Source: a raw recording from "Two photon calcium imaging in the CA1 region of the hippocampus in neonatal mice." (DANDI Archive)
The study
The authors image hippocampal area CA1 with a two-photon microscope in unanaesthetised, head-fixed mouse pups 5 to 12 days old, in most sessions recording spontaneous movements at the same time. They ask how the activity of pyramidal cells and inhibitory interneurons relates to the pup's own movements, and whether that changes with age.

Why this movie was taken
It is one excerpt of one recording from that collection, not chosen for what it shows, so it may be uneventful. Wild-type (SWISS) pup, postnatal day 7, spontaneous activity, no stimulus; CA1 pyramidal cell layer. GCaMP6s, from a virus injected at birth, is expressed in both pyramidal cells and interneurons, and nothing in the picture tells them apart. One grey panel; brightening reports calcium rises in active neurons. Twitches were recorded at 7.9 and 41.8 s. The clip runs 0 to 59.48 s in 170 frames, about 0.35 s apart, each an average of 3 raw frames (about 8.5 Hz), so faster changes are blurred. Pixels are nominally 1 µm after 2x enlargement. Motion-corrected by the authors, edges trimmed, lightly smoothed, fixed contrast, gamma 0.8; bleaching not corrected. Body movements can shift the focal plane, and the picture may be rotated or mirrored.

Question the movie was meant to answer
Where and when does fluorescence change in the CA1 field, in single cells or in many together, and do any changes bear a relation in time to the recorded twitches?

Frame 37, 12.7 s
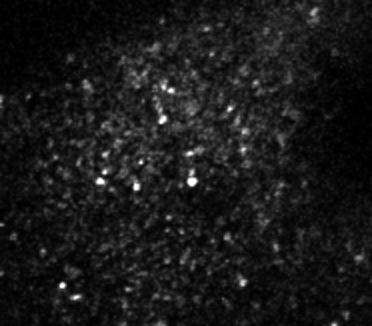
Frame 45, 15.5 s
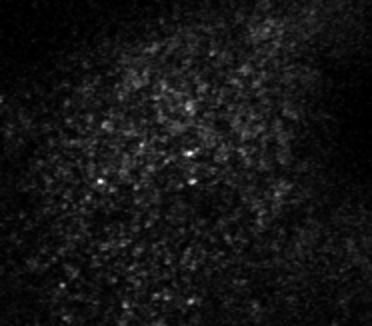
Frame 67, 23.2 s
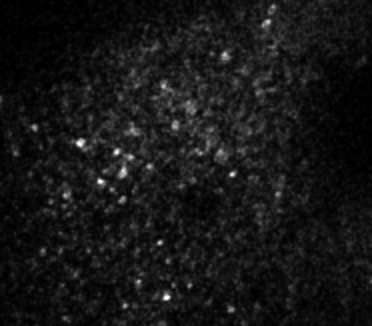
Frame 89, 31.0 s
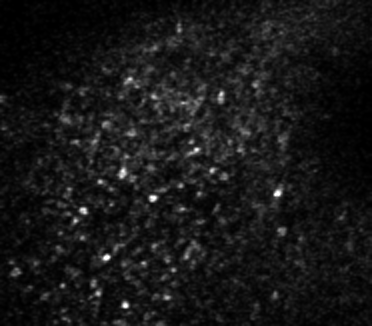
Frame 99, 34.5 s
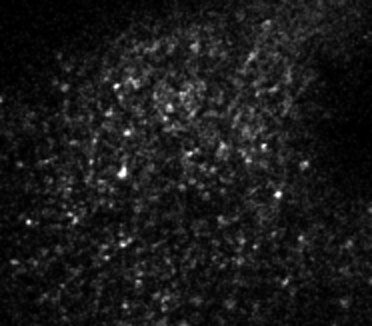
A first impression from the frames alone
Lulls are bridged by one or a few cells that stay or become lit from one event to the next, usually a different cell each time. A left-central spot with high resting signal stays visible from about 12.7 through 18.7-21.8 to 23.2 s. A cell far along the layer is lit at 23.2-28.9 s, dimming and re-brightening around 25 s. A cell beyond the central group is lit at 31.0, 32.0, 33.8, 34.5 and 35.5 s. A cell near the teardrop-shaped one brightens as the 35.5 s event declines and is still lit at 39.1 s. One central cell is lit from 47.5 to 52.4 s. Several of these glows outlast ordinary GCaMP6s decay from one burst, so continued or repeated firing is likely. Inference: persistent firing in a few cells could carry excitability across silence, as an interneuron or a highly connected cell might. Slow calcium clearance, high resting fluorescence or chance survivors could produce the same picture.

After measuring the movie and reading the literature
Mostly slow calcium afterglow, not bridging cells
In a week-old mouse hippocampus some cells look lit during pauses between bursts, but in this clip 67 of 80 such cases fade at an ordinary calcium rate, and none of 619 detected cells stays lit through the longest pause.

Not tested, and first for that reason: whether any cell carries excitability across silence. That needs spikes, a cell-type marker and stimulation, which a one-minute film lacks. What can be tested is whether cells stay lit through lulls, how many, and whether that exceeds chance.

In neonatal CA1, population bursts alternate with quiet. Of the five named cells, three do bridge a measured lull. The far cell fires at 22.9 and again at 25.0 s, fading with tau 3.2 s into the next event. The right-hand cell refires at about 33 and 34.5 s. The late central cell has one compound rise and fades with tau 2.9 s. The cell near the teardrop has one transient after the 35.5 s event. The left-central cell, said to span the longest silence, does not: it fires twice, ten seconds apart, and from 17 to 22 s sits at its bright resting level.

My first cell list missed or displaced three of these cells, so I rebuilt it. Among 619 cells, none is lit throughout the 7.4 s lull at 3 SD or more, one at 2 SD; one bridges the 4.3 s lull; 43, 16 and 20 bridge the three lulls of 1-2 s, far more than 'one or a few'. The total, 80, is not above shifted traces (83 [67-103]) or shuffled durations (97 [82-111]). Inside the lulls 67 of 80 fade with tau of 3.5 s or less, and 77 of 80 show no new rise. The paper takes 2 s for GCaMP6s. Ordinary decay therefore explains most of the bridging in this movie.

Several measurements go the other way. Thirteen of 80 cases decay more slowly than 3.5 s, twice the share of reference transients, and 11 are nearly flat. In the same pup's other clip 30 of 69 are, and one cell fires five times over 19 s. Bridging exceeds the duration null in the P10 movie, and repeat bridgers exceed chance in two of five other movies. Some cells may thus fire on through lulls; mixing of neighbouring signals could also do this. I make no claim beyond the main movie.

Averaging of three raw frames and clipping lengthen apparent glows a little; they cannot make a second rise.

The paper reports bursts, low-activity periods and transients outside bursts. A methods paper from the same laboratory warns of transients on the decay of others and of unequal kinetics. What is left is a count of bridging cells per lull, and it is negative here. The observation is partly right; the persistent-firing reading is not supported.

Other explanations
1. Repeated or sustained firing by a minority. For: B and C; 11 of 80 flat or slow cases; a same-pup cell with five onsets at 6-25 s; excess repeats in other3 and other4. Against as the main cause here: 3 of 80 with a new rise. About 85% that it occurs in some cells; about 15% that it is the main source of bridging in this movie.
2. Cells that carry excitability across silence. Not testable without stimulation. Against necessity: activity restarts after a 7.4 s lull with 0 of 619 cells lit throughout, though unseen cells or inputs remain possible. About 3%.
3. High resting fluorescence: explains A at 17-22 s (about 95%); not B-E.
4. Focus or motion: shifts no more than 0.2 px, spots change independently. Below 2%.
5. Merged neighbours or steady neuropil joining transients in one ROI: not excluded, and could produce flat cases, especially in other4. About 25% that it affects the counts materially.

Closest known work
Nearest: PMC9363116 (opened, passages). Same data: bursts, low-activity periods, transients outside bursts. It differs in lacking a per-lull bridging count in the passages read; that count is all that is left as new, and it is negative here.
PMC7438055 (opened, passages): DeepCINAC, same laboratory and preparation; warns of transients during the decay of another, summation, and kinetics differing between cells.
PMC9762703 (opened, passages): in vivo CA1; entirely discontinuous activity in the first week, inter-burst periods about 2-10 s at P11; no bridging cells in the passages read.
PMC7486410 (opened, passages): early-born GABA hub cells affect neonatal bursts in slices; nothing read on staying lit between bursts.
PMC8060029 (opened, passages): GCaMP6 fluorescence against recorded spikes in visual cortex; decay time by spike number was measured.
PMC4949683, PMC4177675: search abstracts only.

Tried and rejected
First ROI list (521): rejected because A, C and E were displaced or lost; in a check the lookup for A returned a neighbour. Its totals (71 pairs) and those of the rebuilt list (80) agree in direction in this movie. Uniform identity null: replaced by an activity-weighted one. Splicing and drift rejected. Not run: spike deconvolution, full-session data, interneuron marker, stimulation. The reference decays were not recomputed on the rebuilt list. Averaging 3 raw frames blurs gaps below about 0.35 s; clipping flattens peaks and can lengthen apparent decay; the lull threshold is my choice and decides how short a lull counts; a one-minute excerpt gives only 5 lulls. These can inflate or hide short bridging but cannot create B's second rise.

